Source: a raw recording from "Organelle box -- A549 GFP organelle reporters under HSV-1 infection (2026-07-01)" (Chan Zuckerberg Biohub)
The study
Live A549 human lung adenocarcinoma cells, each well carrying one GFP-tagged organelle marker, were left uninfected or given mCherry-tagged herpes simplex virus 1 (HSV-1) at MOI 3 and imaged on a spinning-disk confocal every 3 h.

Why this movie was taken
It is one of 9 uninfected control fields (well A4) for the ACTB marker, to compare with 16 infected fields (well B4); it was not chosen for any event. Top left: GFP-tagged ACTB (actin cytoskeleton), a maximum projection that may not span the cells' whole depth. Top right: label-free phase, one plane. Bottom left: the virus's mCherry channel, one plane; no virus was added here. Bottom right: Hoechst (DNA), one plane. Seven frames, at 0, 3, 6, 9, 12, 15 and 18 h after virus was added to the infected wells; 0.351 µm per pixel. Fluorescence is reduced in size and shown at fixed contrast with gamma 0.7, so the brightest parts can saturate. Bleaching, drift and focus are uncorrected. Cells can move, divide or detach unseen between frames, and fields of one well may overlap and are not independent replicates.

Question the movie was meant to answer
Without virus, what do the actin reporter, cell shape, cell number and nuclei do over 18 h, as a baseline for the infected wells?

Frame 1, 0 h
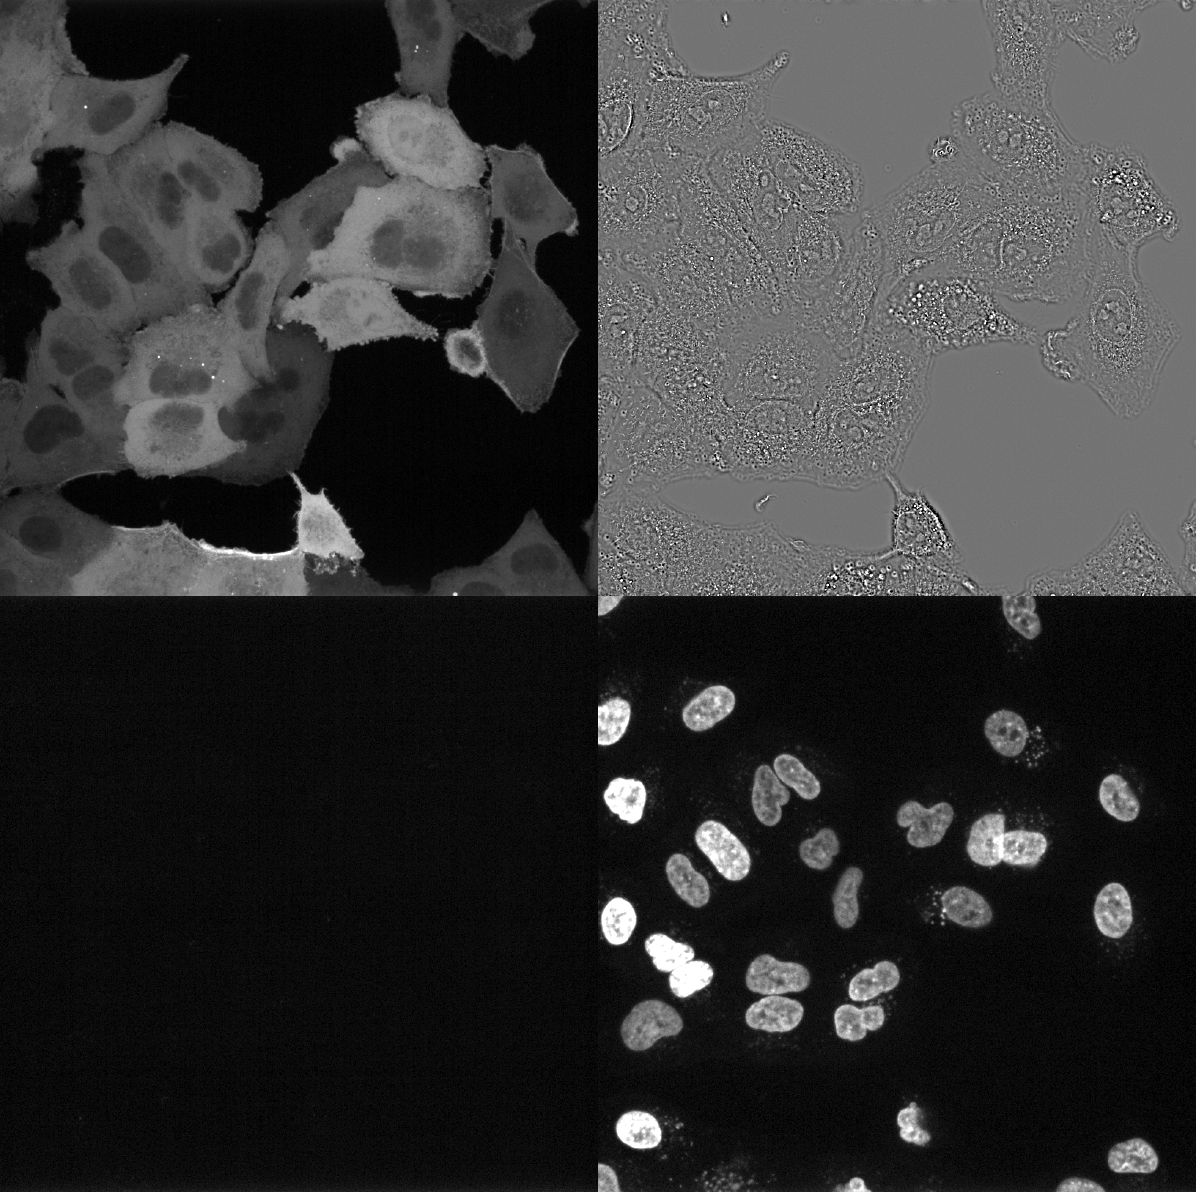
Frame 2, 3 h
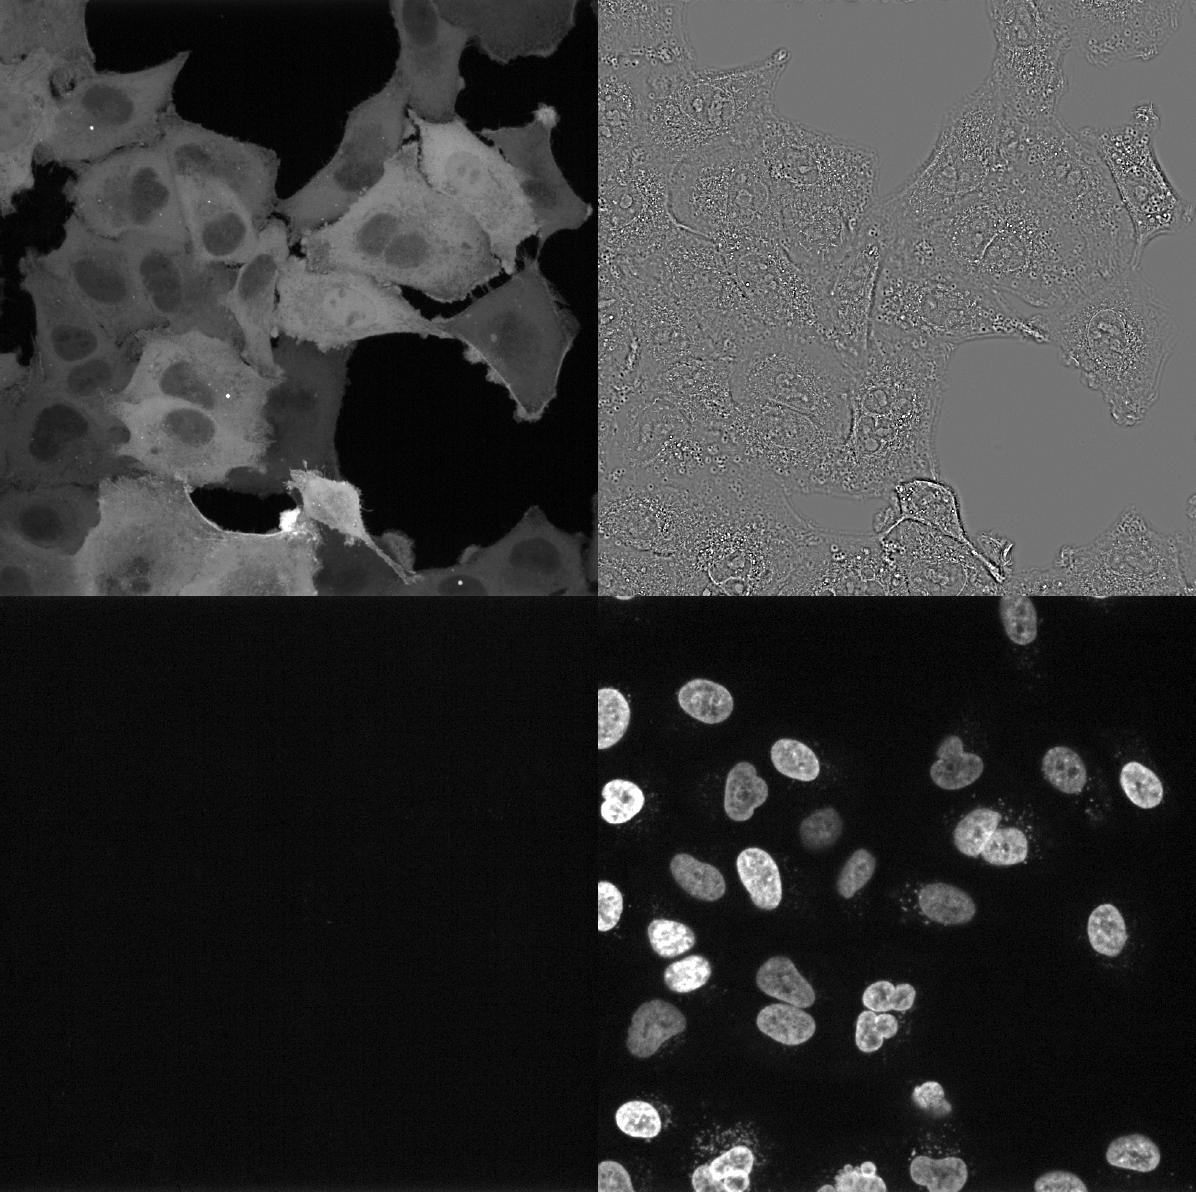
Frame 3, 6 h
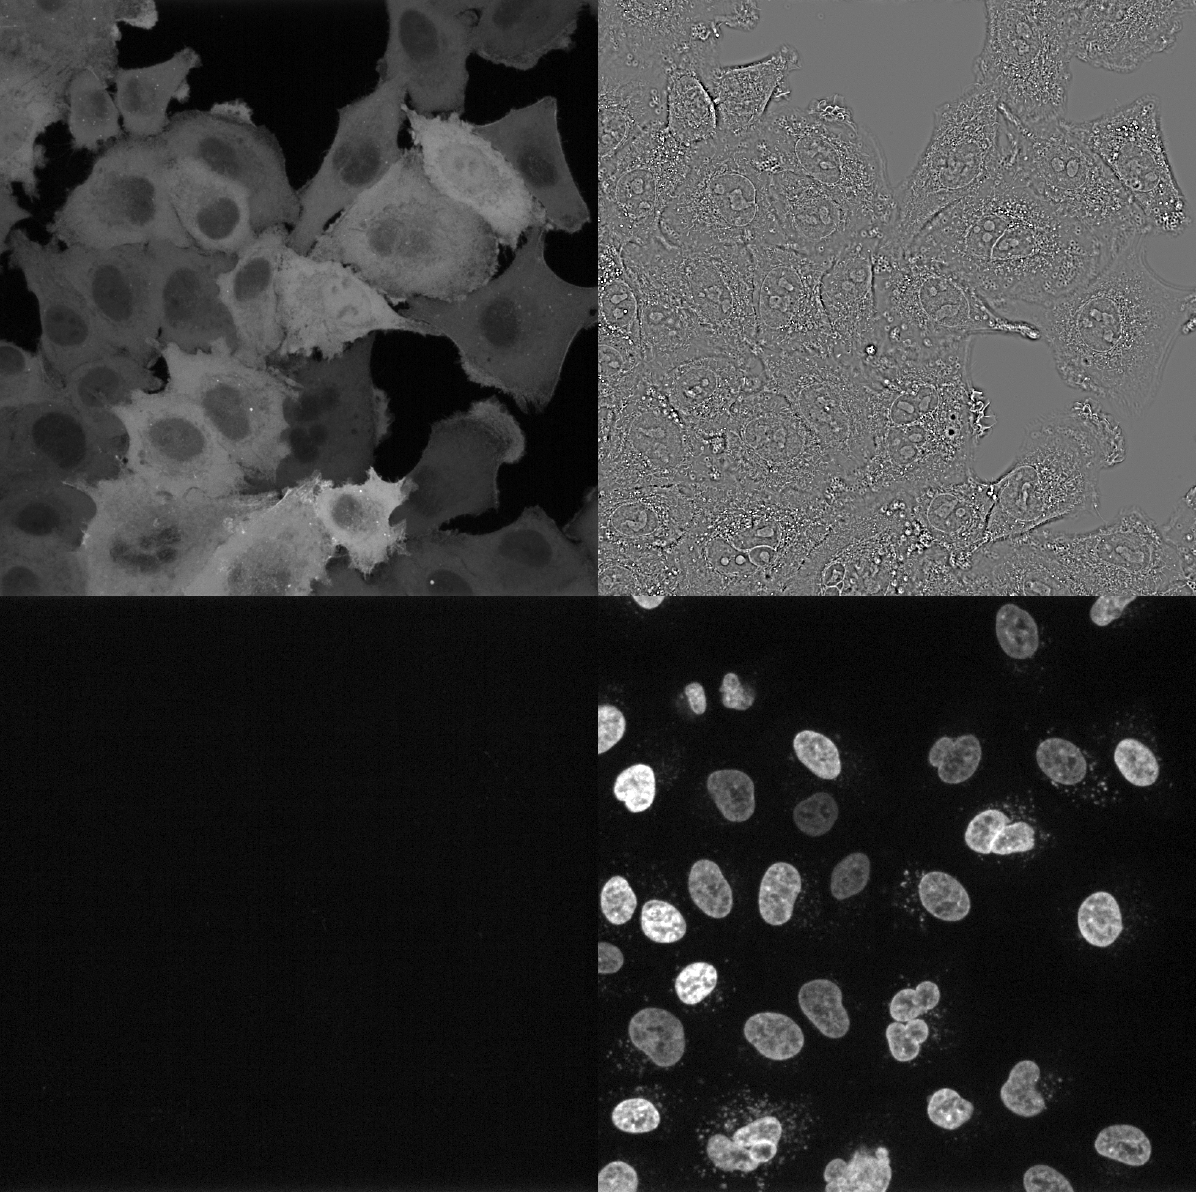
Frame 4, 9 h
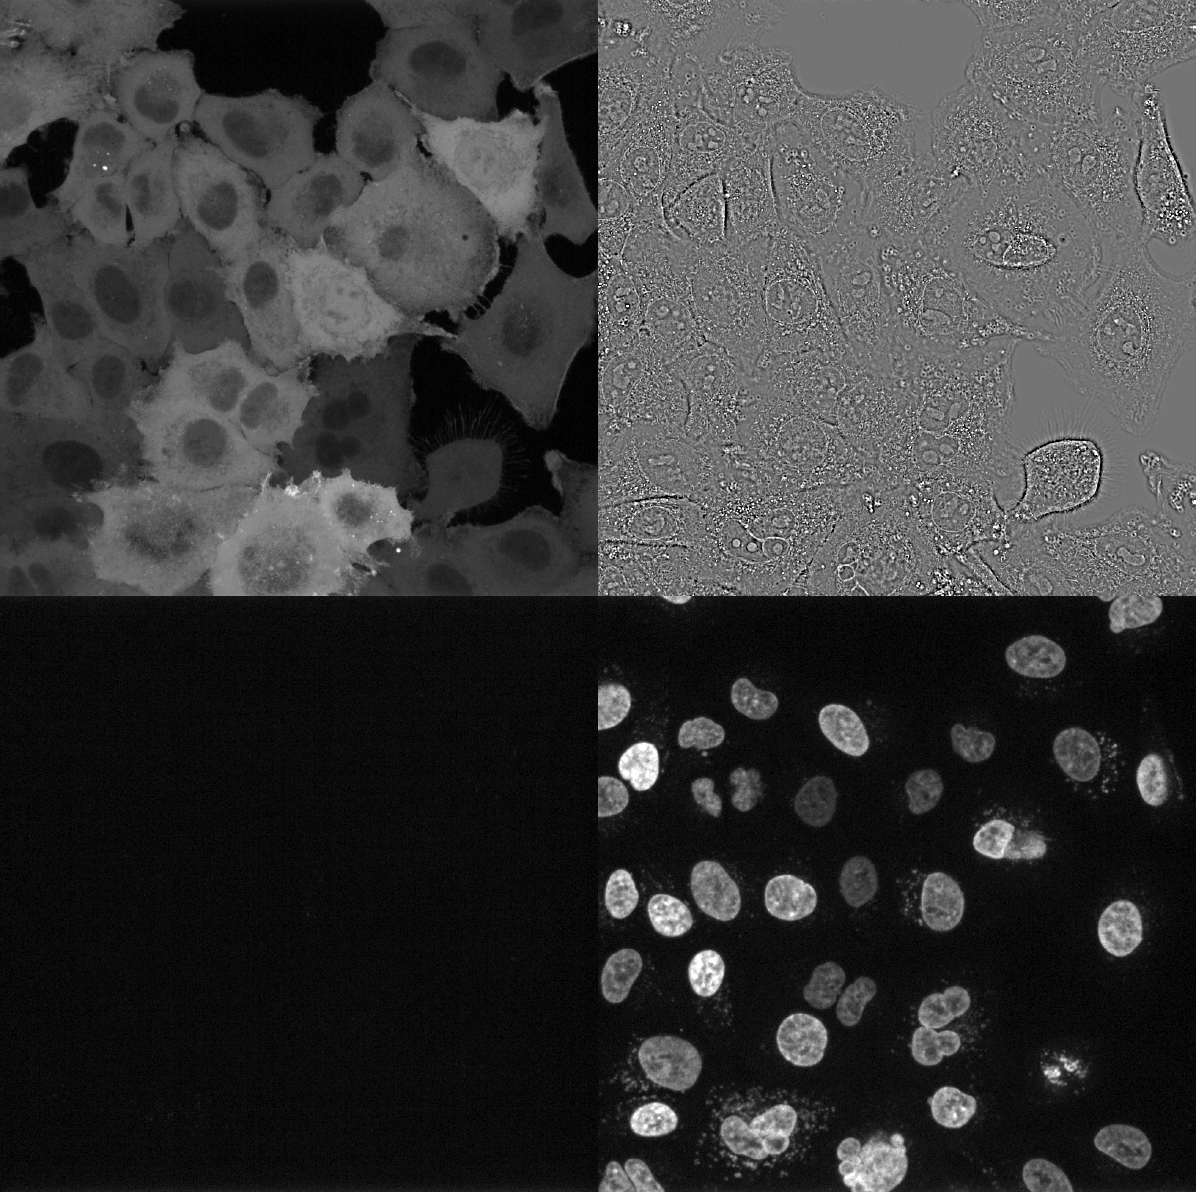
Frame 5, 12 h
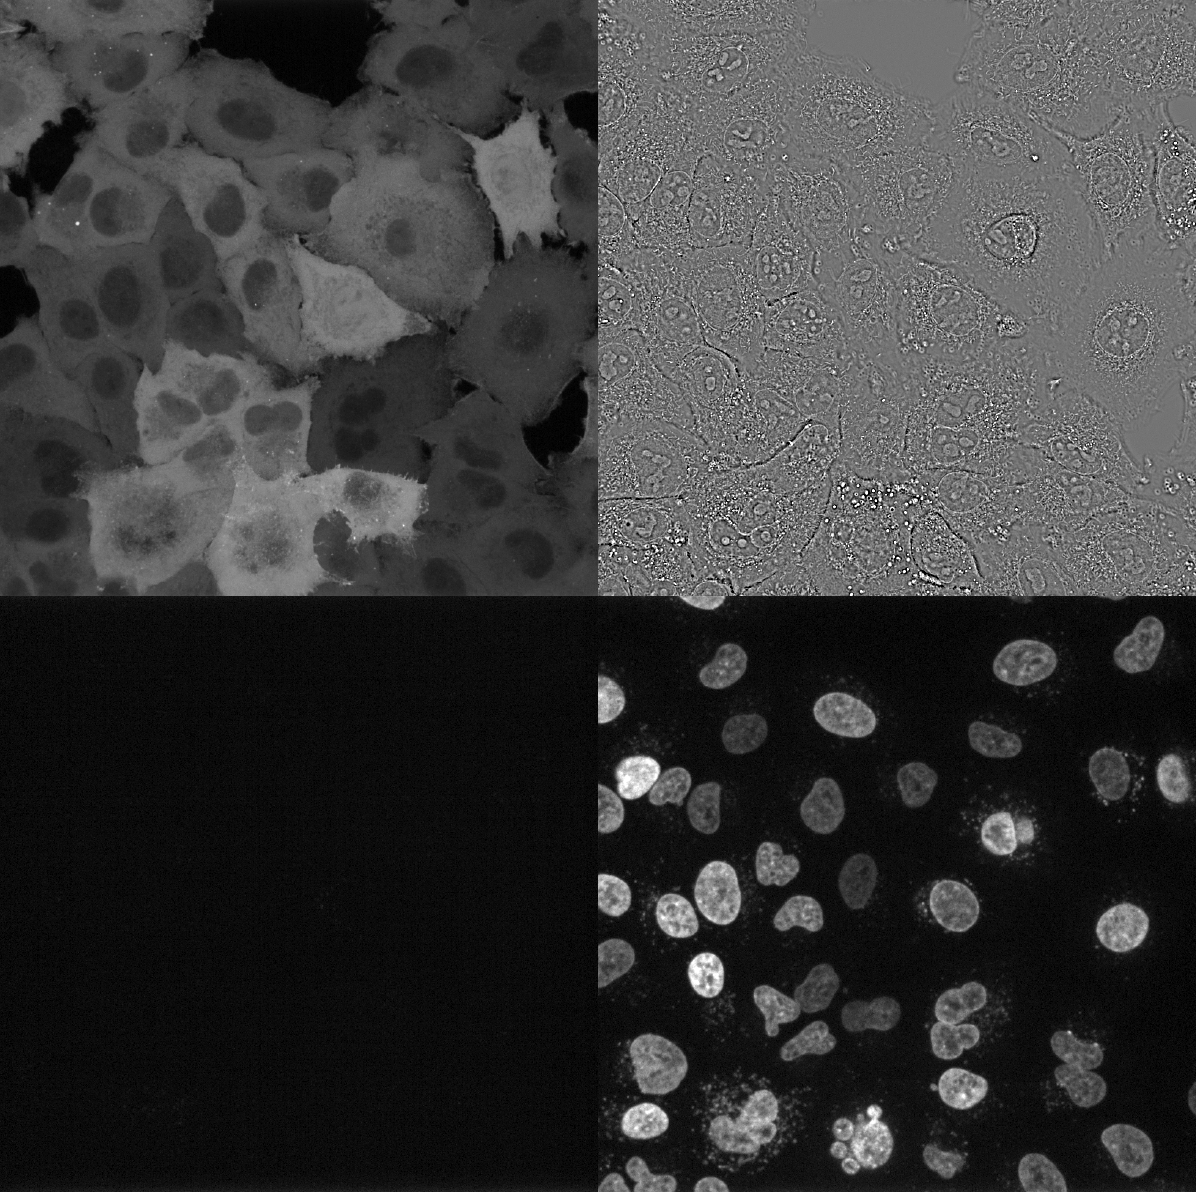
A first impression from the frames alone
Long-lived refractile body around a non-dividing nuclear pair, one nucleus becoming dim and crescent-like: possible cell-in-cell structure. Seen: two nuclei press together from 0 h. From 9 h phase draws a sharp oval contour around them that persists to 18 h, while the broad GFP outline stays spread. At 9-15 h one nucleus stays bright and compact while its partner becomes a blurred, dim patch or crescent against it; at 18 h two small, narrow, bright nuclei lie end to end. Known: entosis or engulfment can leave a rounded inner cell and a displaced, crescent-shaped host nucleus. Inference: a neighbour or sister may lie inside or on top of this cell. A thickened non-cycling binucleate cell remains possible. The contour lasts too long for ordinary mitotic rounding and no division is visible. In the infected wells this could be misread as virus-induced compaction.

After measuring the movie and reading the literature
Two touching nuclei probably overlap, then separate
In one uninfected lung cancer cell that looks binucleate, one of two touching nuclei becomes blurred and partly hidden for three frames and then both lie sharp and end to end, which is more likely nuclear overlap than one cell inside another, although no depth data were available to prove it.

The essential test cannot be run: no z-stack or membrane dye could be examined, so whether the two nuclei share one cytoplasm and overlap in depth is inferred. A GFP test for a border between them was inconclusive.

What is seen is one cell in an uninfected well. Two nuclei touch from 0 h under one apparently continuous GFP-actin outline. The phase edge around them strengthens, from 1.09 times nearby cytoplasm at 0 h to 1.91 at 9 h and 1.57 at 18 h; four other pairs stay at 0.95-1.46. In three of seven frames one nucleus is blurred and partly hidden, with fine contrast 0.136-0.147 against 0.187-0.201 in its partner. At 18 h both are sharp and lie end to end, with matching mean brightness.

The reported dimming is weaker than it looks. Median Hoechst in the blurred nucleus is 0.92, 1.01 and 1.20 times its partner's at 9, 12 and 15 h; it has lost mainly sharpness, visible area and its rim. The fall in total signal to 12 h also occurs in another pair in the field.

Engulfment is not supported. The outline mostly follows the nuclei, with gaps of up to 3.5-4.6 µm. Hoechst fills roughly four fifths of it, against 17-30% in six refractile whole cells, although both traces have limitations. No vacuole is evident, a published criterion for entosis. The absent actin rim is weak evidence, since genuine cell borders often showed little GFP step.

Nuclear overlap in one cell is the best reading, about 70%. Loss of the blurred nucleus's GFP shadow fits (0.85-0.91 against 0.61-0.65), but at 18 h both sharp nuclei also have shallow shadows (about 0.8), so that sign is not specific. Two overlapping cells remain at about 20%: a blurred nuclear patch under a refractile outline occurs in A4_4.

The data format could create part of the appearance. Hoechst is one plane, GFP a maximum projection, phase one plane; display gamma and contrast exaggerate the dimness, and 3 h gaps hide movement. Splicing or whole-field defocus is unlikely because neighbours remain sharp and trackable.

The sequence was found in one of five pairs followed and none of five other movies by eye; the automatic search was unreliable. The nearest paper opened describes nuclei moving within marrow stromal cells and apparently between z-planes. What remains is one probable A549 example and a caution against reading such nuclei as viral compaction or engulfment.

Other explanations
1. Two overlapping neighbours or sisters with similar GFP, about 20% (raised). For: path contrast above the shuffled 95% level occurs beside the target contact too (dark 0.042-0.099 where the strip is all cytoplasm); in A4_8 9 and A4_4 a blurred nuclear patch lies beside a sharp nucleus, in A4_4 under a refractile outline. Against: no line is evident by eye in the target, while the A4_4 pair has a clear GFP line at 15-18 h and dark path contrast 0.12-0.15 on one side at 12-18 h. The test missed or barely saw that A4_4 border at 9 h (0.028, 0.055), so it cannot exclude this rival.
2. Cell-in-cell (entosis or engulfment), about 5%. For: oval outline and D-shaped nuclear profile. Against: little space beyond Hoechst, no evident vacuole, no entering cell, both nuclei sharp at 18 h. No distinct actin rim, but no known cell-in-cell was available as a positive control and GFP steps at genuine cell borders were as weak as 1.00-1.16 in 4 of 6, so that absence is weak evidence.
3. Mitosis hidden between frames, about 2%: nuclei with nucleoli are seen at all times, but 3 h gaps remain.
4. Dying or degraded nucleus, about 1%: it would have to recover by 18 h.
5. Focus, display or other, about 2%: neighbours stay sharp, so whole-field drift alone is unlikely.

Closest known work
Nearest: PMC10848534 (opened, passages): nuclei of human marrow stromal cells in neural induction move within the cell and appear to move in different z-planes; binucleate cells form without fusion. Same: nuclear movement within a cell and apparent z shifts. Differs: cell type, induced state, lobed or tailed nuclei. What is left as new is one probable example in an uninfected A549 cell with a strengthened phase outline.
PMC7563411 (opened, passages): entosis criteria are one cell inside another, crescent outer nucleus, vacuole and no membrane fusion. Same: crescent-like profile. Differs: no evident vacuole or inner cytoplasm.
PMC6199859 (opened, passages): staurosporine gives flat polynucleated A549 cells. Same: flat A549 cell with more than one nucleus. Differs: drug-induced, nuclear overlap not described in the passages read.
PMC4845473 (not opened; search abstract): overlapping nuclei hinder tracking in 2D movies.

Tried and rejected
Ring-contrast ranking in six movies: the target ranked only 2nd to 7th in its own field, so outline strength does not single it out. Watershed could not split the pair at 6-15 h. First outline trace cut into a nucleus; retrace constrained near Hoechst. Brightness at hand-placed points landed on nucleoli and gave the opposite sign, blurred/sharp 1.23-1.74 at 9-15 h; replaced by larger masks, which also gave no clear median dimming. The unevenness search was not discriminating. The first border test included surrounding cells and was uninformative; the flanking-cytoplasm version was inconclusive. Total Hoechst as evidence for leaving and re-entering the plane was dropped because the low pair falls as well. Nuclear-rotation search found nothing relevant.

